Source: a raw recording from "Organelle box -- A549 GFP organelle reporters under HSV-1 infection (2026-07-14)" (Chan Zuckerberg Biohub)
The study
Live A549 human lung adenocarcinoma cells, each well carrying one GFP-tagged organelle marker, were left uninfected or given mCherry-tagged herpes simplex virus 1 (HSV-1) at MOI 3 and imaged on a spinning-disk confocal.

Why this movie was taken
It is one of 32 infected fields (wells C5, D5) filmed with this marker, alongside 18 uninfected fields (A5, B5); the collection follows organelle reporters with and without virus. It was not chosen for what it shows and may be uneventful. Four panels show one field. Top left: GFP-tagged PNPLA2, a marker for lipid droplets (maximum projection, which may not span the cells' whole depth). Top right: label-free phase, one plane. Bottom left: the virus's mCherry, which fills infected cells, one plane. Bottom right: Hoechst (DNA), one plane. Six frames, at 0, 3, 6, 9, 12 and 15 h after virus was added; 0.351 µm per pixel. Cells can move, divide or detach unseen between frames. Fluorescence is shown with gamma 0.7 and fixed contrast; the brightest parts can saturate. Bleaching, drift and focus are not corrected.

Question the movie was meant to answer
Do the PNPLA2 signal, cell shape, viral mCherry and DNA stain change over 15 h after virus is added, and if so when and in which cells?

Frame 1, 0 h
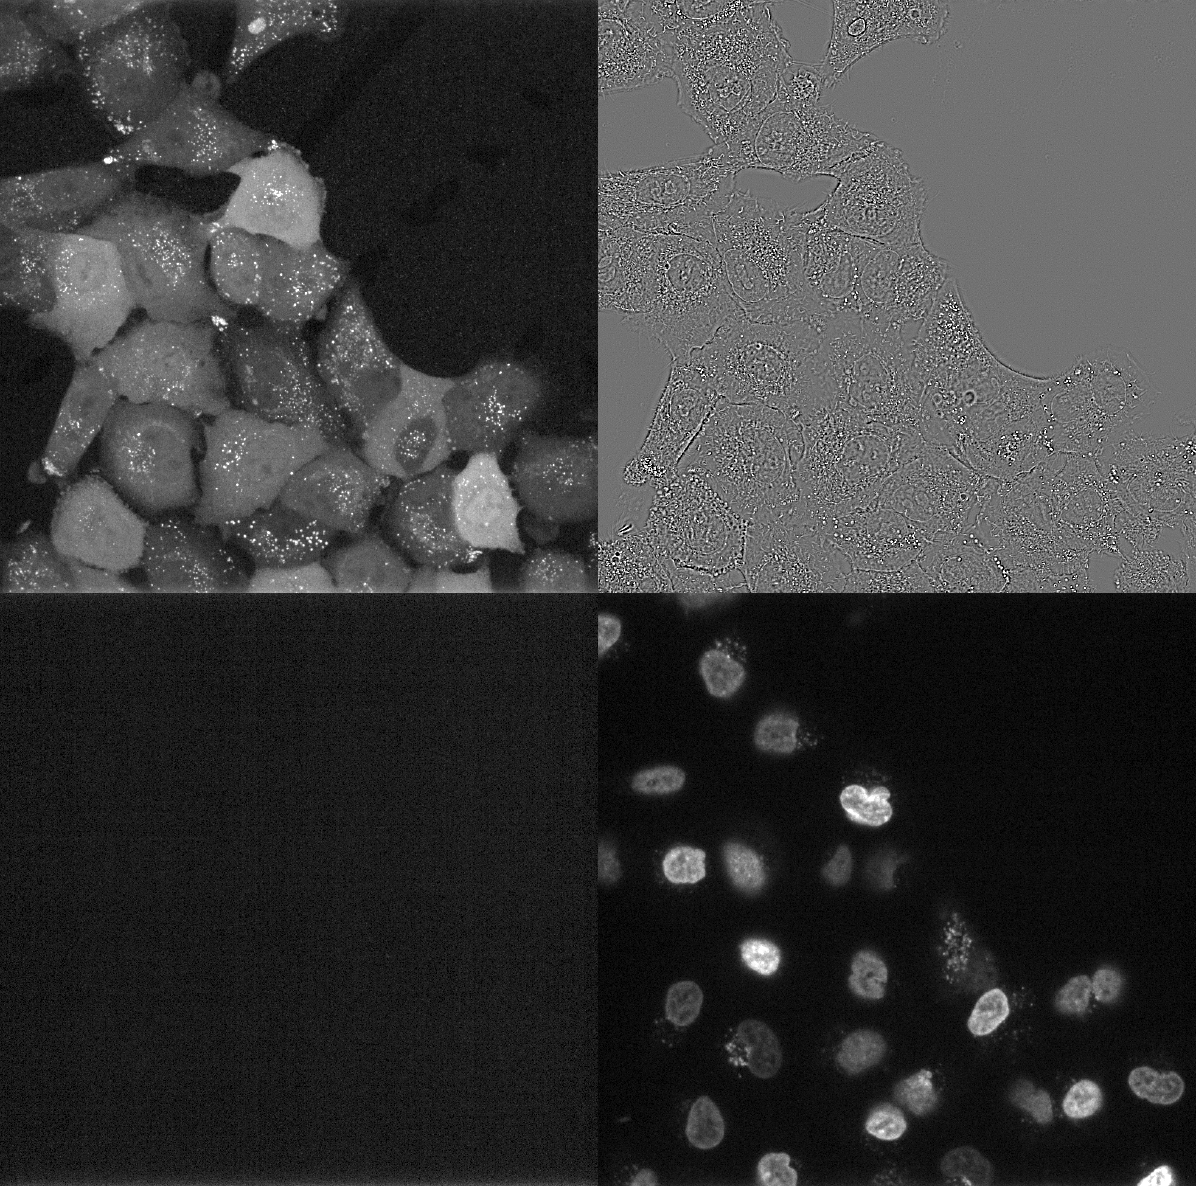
These A549 cells, derived from a lung adenocarcinoma, store neutral fat in lipid droplets, and GFP-tagged PNPLA2 (ATGL) labels the lipase that begins breaking that fat down at the droplet surface. In other work, PNPLA2 moves between droplets and other cellular pools, and its activity depends on co-activators and inhibitors, so this signal reports where the enzyme is rather than how fast fat is burned. HSV-1 fuses with the cell, sends its capsid to a nuclear pore and transcribes and replicates its DNA in the nucleus; the experiment asks whether that takeover alters droplets, cell shape and chromatin.

At 0 h the cells are in their starting state. They form a flat, cohesive sheet bordering open substrate, with spread edges in phase. PNPLA2 sits on scattered puncta, often gathered around the nucleus, over a diffuse pool whose brightness differs greatly between neighbours, probably from uneven reporter expression. No mCherry rises above background, as expected before viral genes are expressed; this does not show which cells have taken up virus. Hoechst shows mostly smooth interphase nuclei, a few lobed or paired, with no obvious mitosis. Several cells also have Hoechst-positive cytoplasmic specks beside the nucleus, probably dye trapped in lysosomes, already present before any viral effect.

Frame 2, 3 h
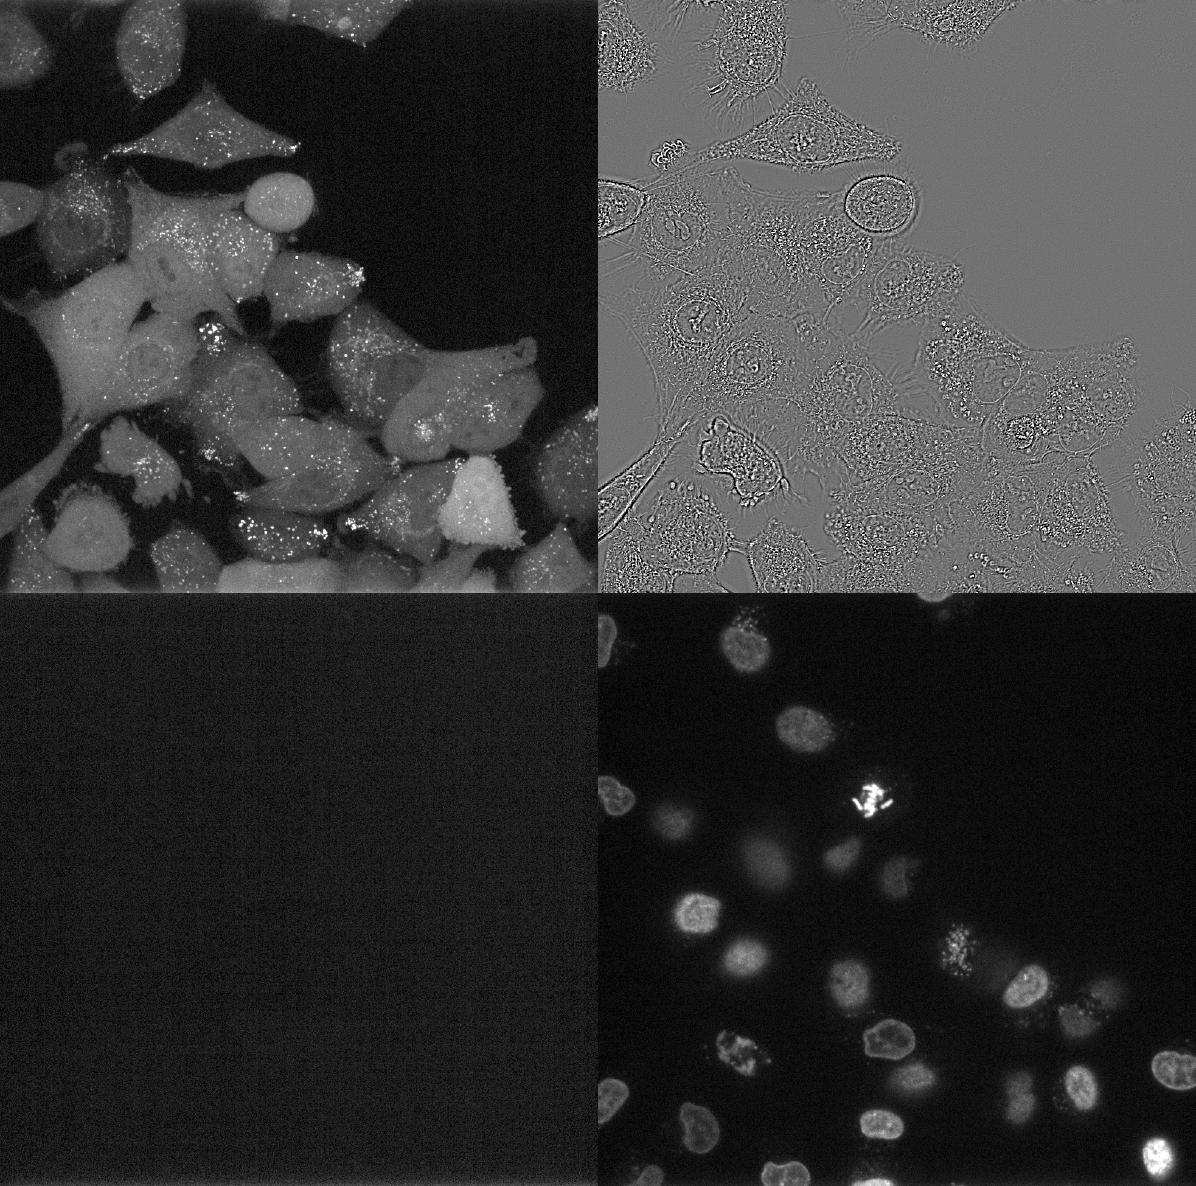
The sheet is loosening: many cells have pulled in their margins and separated, so gaps now open between former neighbours and cell cover falls from about 61% to 52% of the field. Phase shows fine retraction fibres still tethering some of them to the substrate. This probably reflects weakened adhesion or greater contractility. Uninfected fields filmed with the same marker instead spread to cover more ground over their first 3 h, so ordinary motility or imaging is an unlikely cause. Virus entry, early viral genes or something else in the inoculum is more likely, although no mCherry is yet above background to identify infected cells.

One edge cell, probably the strongly PNPLA2-expressing one with the lobed nucleus at 0 h, has rounded up with condensed, scattered chromosomes, as in prometaphase. HSV-1 restrains cell division in other work, so this cell may be uninfected or not yet under viral control. Another cell has shrunk to a ragged outline with clumpy Hoechst signal, perhaps from stress, although its perinuclear specks overlap the nucleus.

PNPLA2 puncta persist, with some gathered at cell tips and margins, probably as retracting cytoplasm crowds droplets together. There is no clear field-wide loss or gain per cell area.

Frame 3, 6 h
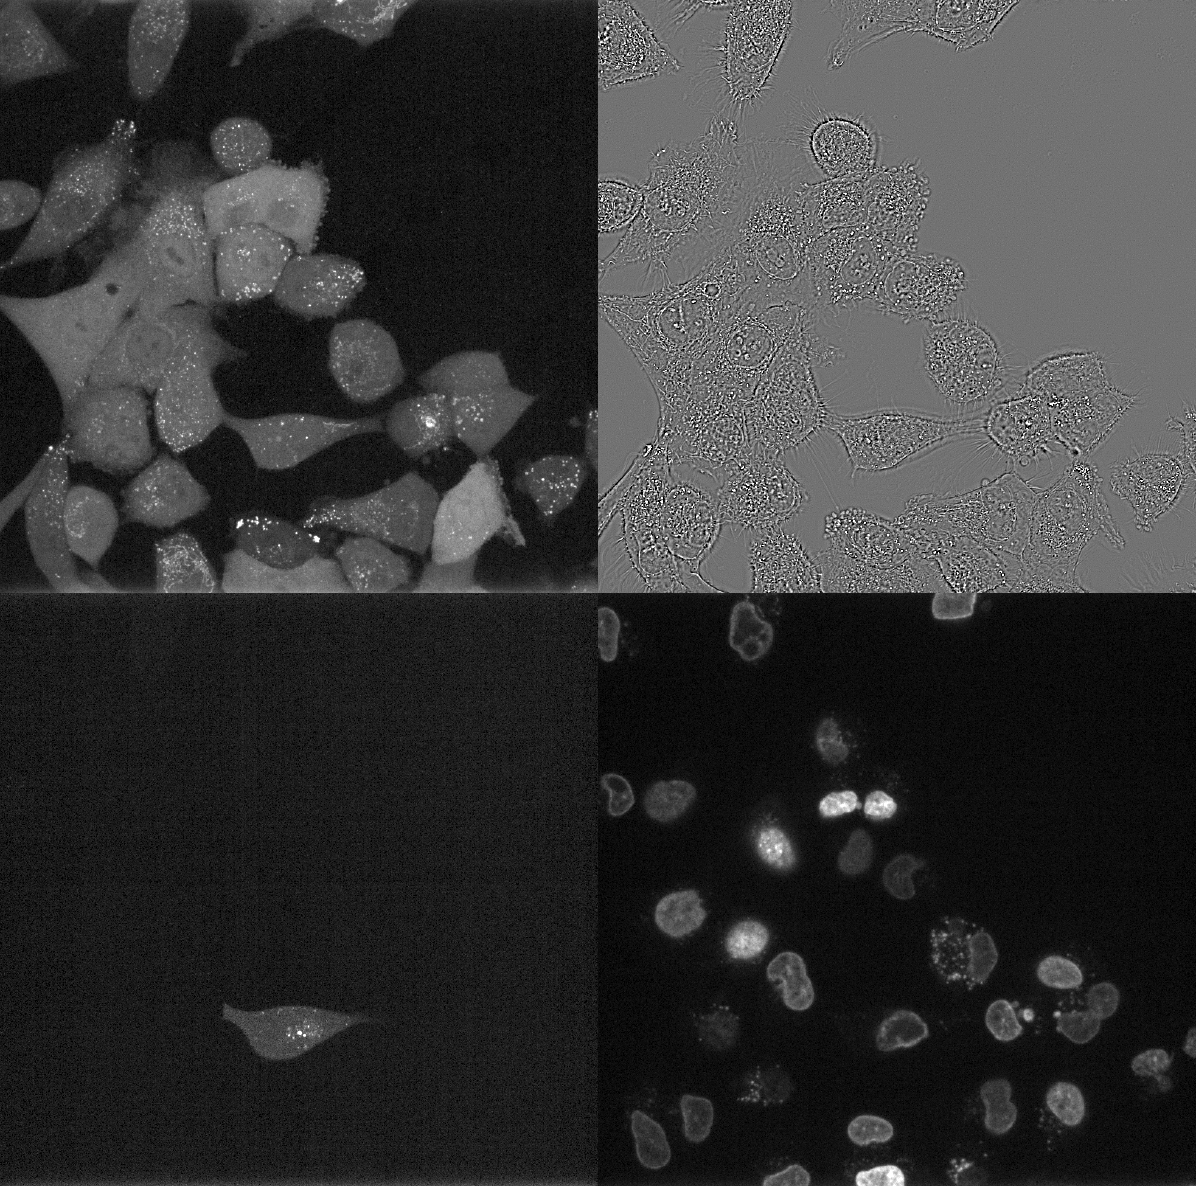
Viral gene expression has now become clearly detectable in one cell: a spindle-shaped cell stretched across the widening gap fills with mCherry, brightest in spots over or beside its nucleus. A second cell, at the field's edge, only just rises above background. At MOI 3 many others have probably taken up virus and lag behind in reporter expression.

Host chromatin may already be moving outward. The mCherry-positive nucleus has a Hoechst-bright rim and dim interior, and so do a few nuclei with little or no mCherry. About a quarter of the nuclei measured here are strongly rim-bright, against 0–8% in uninfected fields at the matching frame, so some probably contain replication compartments before the reporter shows; in Vero cells these enlarge and displace chromatin from about 4 h [PMC6832731]. Nuclear tilt during contraction could add to this.

The sheet continues to break up as neighbours contract. A previously triangular cell has probably rounded up; its nucleus is not condensed, so this looks like lost adhesion rather than mitosis. The prometaphase cell has divided, leaving two compact daughter nuclei side by side in flattened, strongly PNPLA2-expressing cytoplasm.

The ragged cell from 3 h appears to have spread again, weakening the stress reading. PNPLA2 puncta persist; the mCherry-positive cell has relatively few, within the range of its neighbours.

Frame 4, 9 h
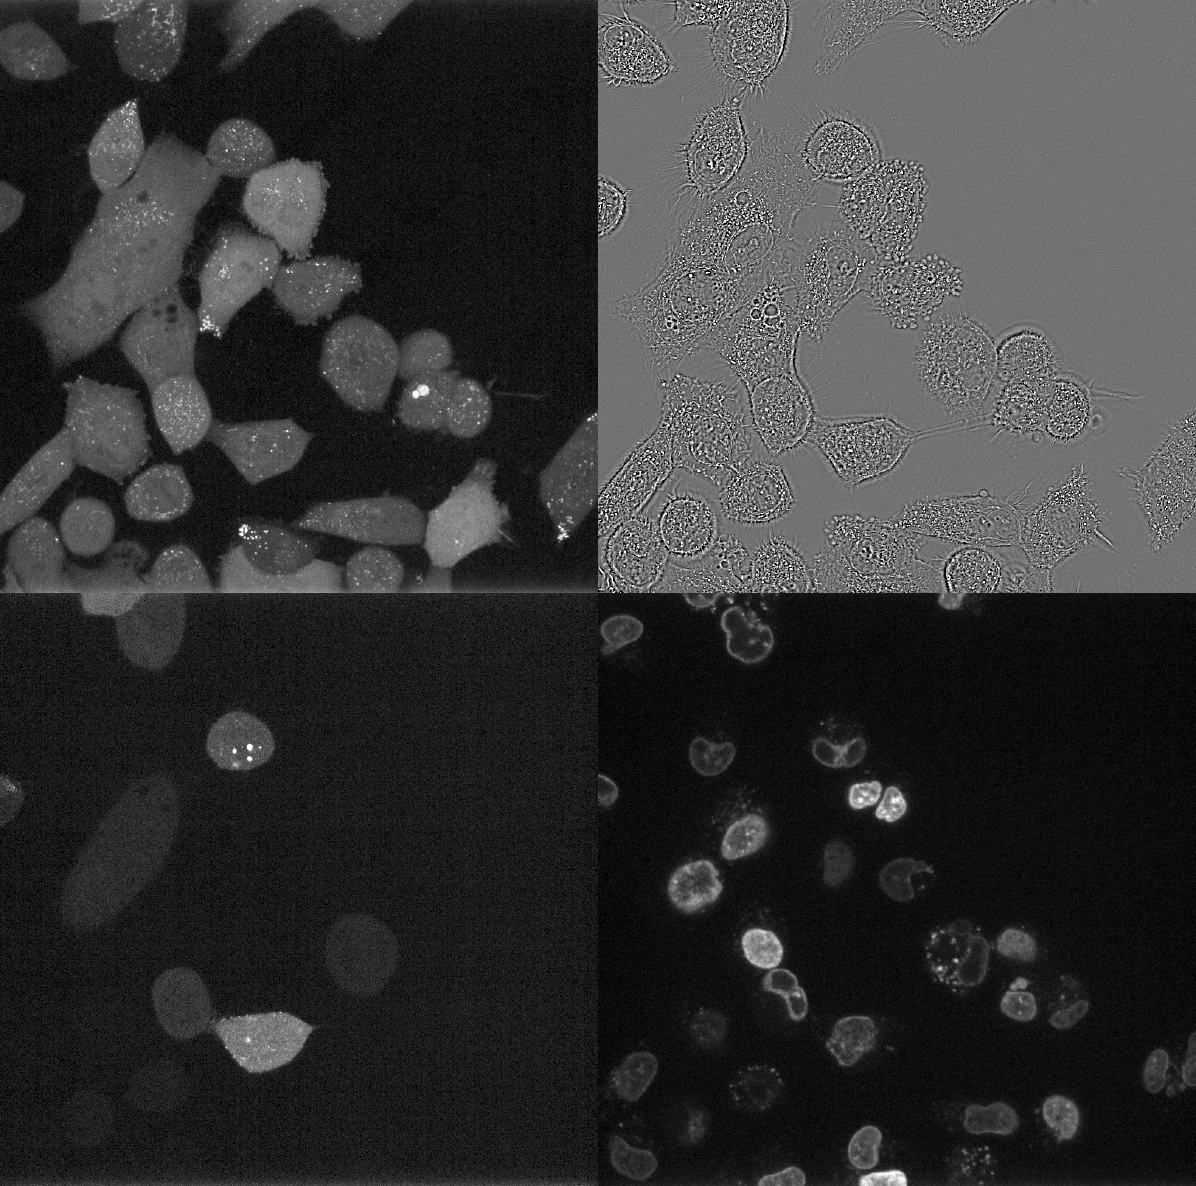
Viral gene expression is now spreading through the field, though cells reach it at very different times: about ten cells rise above background, most only faintly. The first mCherry-positive cell is brighter and has drawn in its long process, leaving a thin tether.

Two flat neighbours have probably fused. At 6 h they were separate cells divided by a seam and partial gap, one rich in PNPLA2 puncta; now a single outline with no visible boundary holds both nuclei, and faint mCherry is equal throughout. HSV-1 fusion glycoproteins on the surface could do this, although a boundary hidden by overlap remains possible.

The triangular cell that rounded by 6 h is among the brightest, so its rounding now looks more probably viral, beginning before its mCherry was detectable. Several mCherry-negative cells have also contracted. Uninfected fields keep spreading, so these too may be infected but not yet expressing.

The rounded cell's nucleus shows Hoechst bands around darker lobes, and the cell beside the first expresser has two hollow lobes. Some mCherry-negative nuclei are rim-bright too, whereas nuclei in uninfected fields mostly stay filled, so replication compartments displacing chromatin are the likely cause.

PNPLA2 puncta persist in mCherry-positive cells, with no consistent loss. The two daughter nuclei of the earlier mitosis are mCherry-negative and lie pressed together within one outline.

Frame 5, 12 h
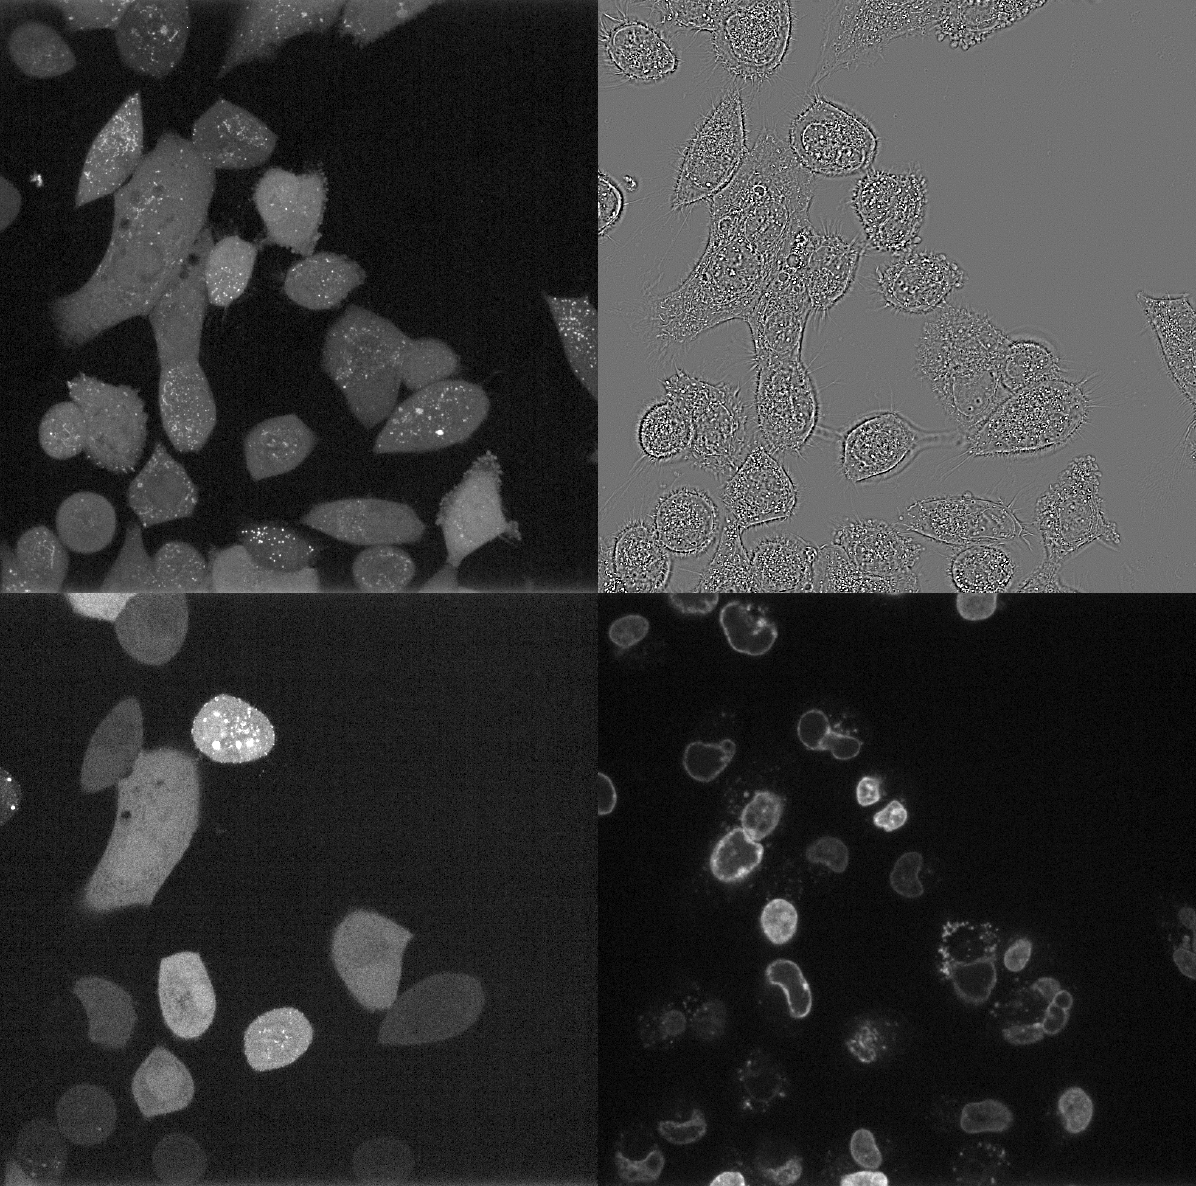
Viral gene expression is accelerating: mCherry now rises above background in about half the cells or more. The elongated cell left of the first expresser and the bright rounded cell gain most, the large binucleate cell and the flat cell to the right follow closely, and the first changes much less. The rounded cell has gained many mCherry spots, perhaps protein aggregates or vesicles. Rounding does not track expression closely: this cell has partly re-spread, the large cell stays flat, and a small mCherry-negative cell beside it has contracted.

Chromatin evidence is stronger. One nucleus in the large cell goes from clumpy to rim-bright, and the elongated cell's two hollow lobes have become one hollow bean, while the mCherry-negative cell just above it keeps a smooth, filled nucleus. Replication compartments probably push host DNA outward; in uninfected fields such hollow nuclei stay rare. Some mCherry-negative nuclei here are indented, one of them since 0 h, so indentation alone is not a sign of infection.

Two rounded neighbours now appear as one spindle containing several nuclear lobes, scattered PNPLA2 puncta with two large clumps, and even, faint mCherry; virus-driven fusion is probable, but overlap or an unseen departure remains possible. PNPLA2 puncta persist in mCherry-positive cells at a density no lower than in their mCherry-negative neighbours.

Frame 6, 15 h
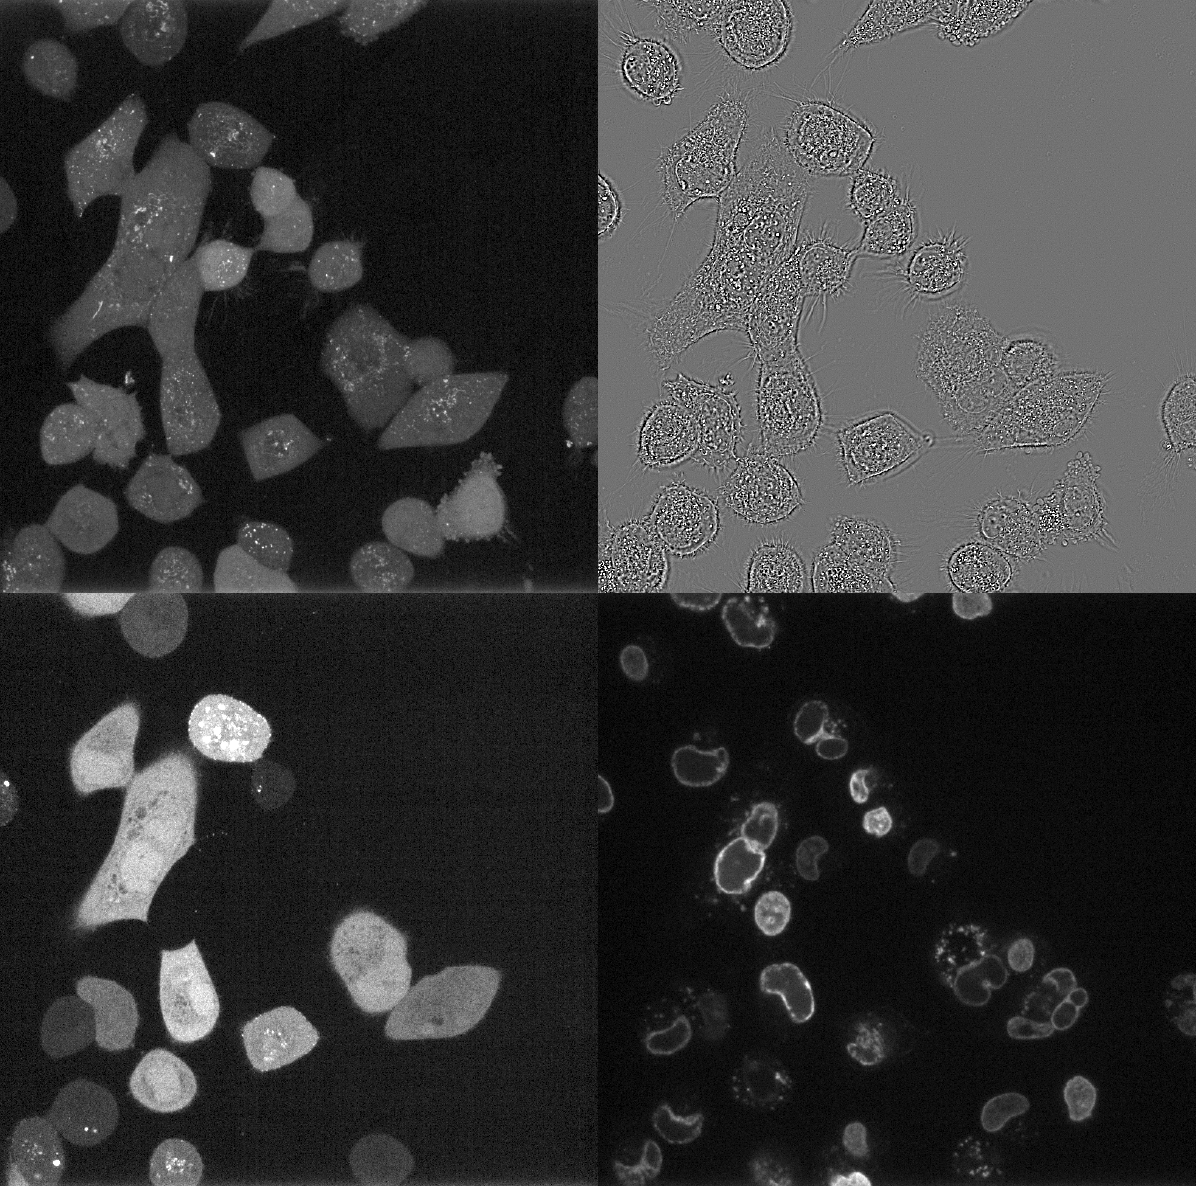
Viral expression is intensifying in cells already infected while at least two new cells join, yet about a dozen remain at background. The narrow cell touching the large cell brightens most, the rounded cell keeps rising, and the large, elongated and flat cells also gain mCherry; the first expresser has nearly levelled off. The narrow cell's nucleus is now a rim-bright bean and the large cell's rims have sharpened, whereas the mCherry-negative cell between the large and elongated cells keeps a filled nucleus. Expanding replication compartments remain the likely cause. The large cell's nuclei now stand out in mCherry, probably as organelles exclude it from surrounding cytoplasm.

The daughters of the earlier mitosis have drawn apart into two rounded bodies and only one is faintly mCherry-positive, so they do not share cytoplasm. The multinucleate spindle brightens evenly, consistent with shared cytoplasm but not proving fusion.

Contraction continues in mCherry-negative cells, and cell cover is now about a third of the field, roughly half its starting value, while the newly bright narrow cell broadens.

PNPLA2 puncta are dimmer and fewer than at the start, but their density per cell area is no lower in mCherry-positive cells than in their neighbours and falls by a similar or greater proportion in uninfected fields. Bleaching or time in culture probably explains much of this, so droplet loss is not shown to be viral.

